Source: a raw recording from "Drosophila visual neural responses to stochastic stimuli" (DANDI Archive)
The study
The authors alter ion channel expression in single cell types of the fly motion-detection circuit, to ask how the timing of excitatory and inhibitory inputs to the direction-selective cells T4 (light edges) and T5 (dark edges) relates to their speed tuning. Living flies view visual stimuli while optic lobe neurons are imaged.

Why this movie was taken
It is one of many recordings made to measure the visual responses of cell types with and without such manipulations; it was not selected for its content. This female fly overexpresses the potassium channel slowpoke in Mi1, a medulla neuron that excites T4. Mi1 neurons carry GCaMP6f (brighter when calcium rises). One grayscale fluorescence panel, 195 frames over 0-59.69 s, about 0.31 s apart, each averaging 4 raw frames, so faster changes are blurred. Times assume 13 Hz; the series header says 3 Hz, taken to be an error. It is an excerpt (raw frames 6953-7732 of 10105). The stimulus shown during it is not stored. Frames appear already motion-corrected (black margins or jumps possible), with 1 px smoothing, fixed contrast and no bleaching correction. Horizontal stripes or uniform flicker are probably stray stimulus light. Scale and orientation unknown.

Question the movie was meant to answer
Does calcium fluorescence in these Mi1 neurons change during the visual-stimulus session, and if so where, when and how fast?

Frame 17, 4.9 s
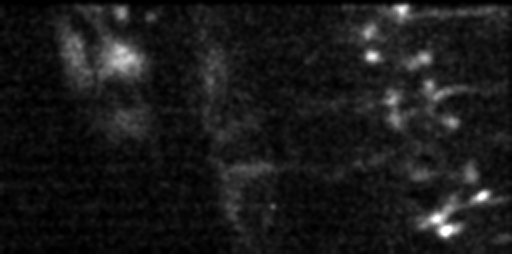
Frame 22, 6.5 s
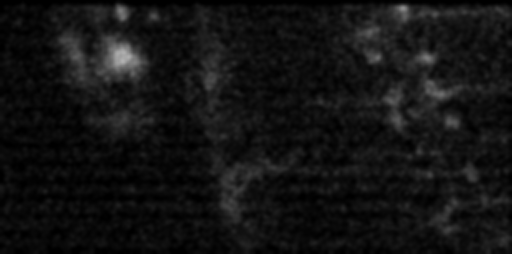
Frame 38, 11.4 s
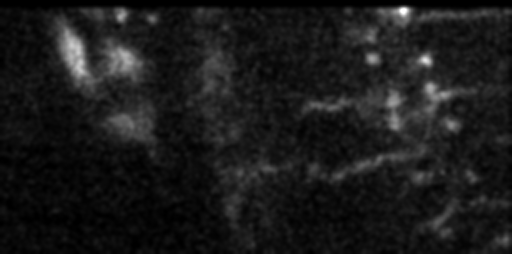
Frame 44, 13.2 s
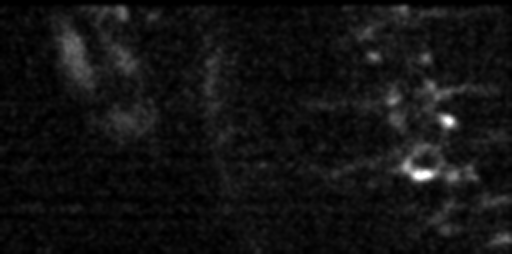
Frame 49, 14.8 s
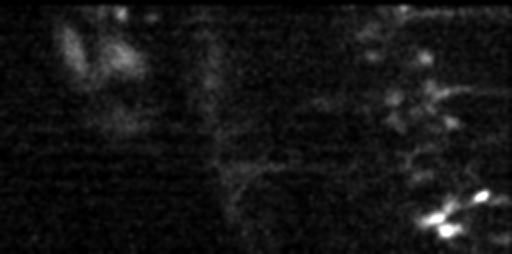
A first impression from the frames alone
Slow recurrence of about 10 s in the elongated process, roughly alternating with its neighbouring patch. Seen in frames and notes: the elongated process begins to brighten near 0.9, 10.2, 18.5, 29, 39.7 and 48.6 s, with a weak recovery at 59.7 s. The gaps are about 8-11 s. It is high in the 1.5, 11.4, 19.1-22.2, 31.7, 41.2-43.7 and 51.1-53.2 s frames. The compact patch beside it is high near 4.9-6.8, 15-16, 21.5-24, 45.8-48 and 56-57 s, so it often fills the troughs; near 33-36 s the second compact patch does so instead. The notes treat each rise as a separate event and miss the recurrence. Inference: a slow stimulus cycle, an internal network or state rhythm, or periodic tissue movement could pace it. Within-cycle dips, such as 42.5 s, and the missing patch peak near 35 s show that it is not strictly periodic.

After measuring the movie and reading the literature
Ten-second calcium rhythm follows the stimulus cycle
One Mi1 column brightened around the start of all six stripe periods in this clip, because the recording alternates between two five-second screen conditions whose stray light shows as faint stripes in the same frames; its neighbour did the opposite in only four of the six.

Not testable here: the stimulus log, a uniform-gray recording and the full 10105 frames are missing, and the source paper could not be opened. The protocol is therefore inferred.

Mi1 neurons carry light-increment signals through the medulla, one per visual column. The first reader saw an elongated process brighten about every 10 s while a neighbouring patch filled the gaps, and left stimulus cycle, internal rhythm or movement open.

The recurrence is real. The process and the upper thin neurite share one trace (r=0.98), so are probably one cell. Both are brighter around onset than later in 6 of 6 cycles, and the bar's autocorrelation peaks at 9.5 s (0.46, p=0.010).

The alternation is weak. The patch takes the opposite sign in 4 of 6 cycles, but overall correlation is about zero, negative lagged correlation does not exceed surrogates, and the patch has no 10 s peak of its own. It tends to lag the bar by 3.4 s.

The likely pacemaker is visible outside the cells. Faint horizontal stripes, probably projector light, switch on for 5 s and off for 5 s in 6 of 6 movies, eleven-fold in power here, with neighbouring-band and column controls nearly flat. The switch is abrupt and then level, so neither a scan beat nor the four-frame averaging explains it. Bar and neurite lock to it (44% and 40% of variance, p<0.001). In this movie 16 of 30 regions lock at 10 s, against 0-2 at seven other periods; in the other five, 18/20 to 18/27 lock at 10 s and at most 4 elsewhere. Regions overlap in origin: each movie holds only 3-9 clusters of similar traces. Removing the cycle drops the bar's peak to 0.11.

Against this reading, 55% of the bar's variance lies outside the cycle, one bouton keeps a residual peak of 0.33, about half of this movie's regions do not lock, and the bar starts rising before the stripes appear. The bar correlates modestly with tissue shifts (-0.23 to -0.34), but the shifts are barely periodic; axial focus was not measured. A six-cycle excerpt cannot show a longer stimulus sequence.

Stimulus pacing is about 96% likely. A related fly study used 5 s uniform interleaves, though it says filters kept stimulus light out of its images (PMC10522332); Mi1 responses to light are established (PMC13211874). The finding is ordinary. What remains useful is that the stripes can recover the missing on/off timing.

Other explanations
Internal rhythm (about 2%): for, neighbouring columns differ in phase and the bar rises before stripe onset; against, 6 of 6 movies share a 10 s clock measured outside the cells, and locking fails at other periods.
Tissue movement or focus (about 1%): for, bar-shift correlation -0.23 to -0.34; against, weak shift periodicity (0.12-0.27) and adjacent ROIs differ. Axial focus not measured.
Stray light added to the ROI (under 1%): background change about 2 raw units against hundreds.
Averaging or scan beat producing the clock (under 1%): the stripe power jumps within about 1 s and stays flat for 5 s in 6 of 6 movies, and a square wave fits better than a sinusoid in 6 of 6 (R2 0.57-0.78 against 0.50-0.62).
Chance (under 1%): bar alone p about 0.01 on a chosen ROI; the clock and wrong-period controls remove this.
Reciprocal inhibition between columns (under 2%): for, opposite sign in 4 of 6 cycles; against, no negative correlation beyond surrogates, and a shared clock with different phases suffices.

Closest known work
Nearest for the response: PMC13211874 (opened in passages). Same: Mi1 GCaMP6f calcium follows full-field light steps and noise. Differs: C2 silencing, no potassium-channel manipulation, other timing.
Nearest for the timing: PMC10522332 (opened in passages). Same: interleaves typically 5 s, imaging 6-13 Hz at 930 nm. Differs: gratings, lobula plate neurons, no Mi1, filters said to block stimulus light.
PMC8371135 (opened in passages): Tm9 flash and noise responses; different cell type.
PMC9474608: source paper, could not be opened.
Left as new: nothing biological; only that stray stripes can recover the on/off timing of these files.

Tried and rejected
Counterphase at zero or other lag: not beyond surrogates, although 4 of 6 cycles have the opposite sign. Rhythm specific to slowpoke: also in nAChR-RNAi and Shaker-DN. Broad row-noise amplitude averaged over fitted on and off times does not separate them (16.3 on, 18.1 off), probably because slow gradients dominate; narrow stripe-band power does. Mean background as clock: weak, autocorrelation 0.09-0.22. Scan beat or frame averaging as source of the clock. In-plane motion.

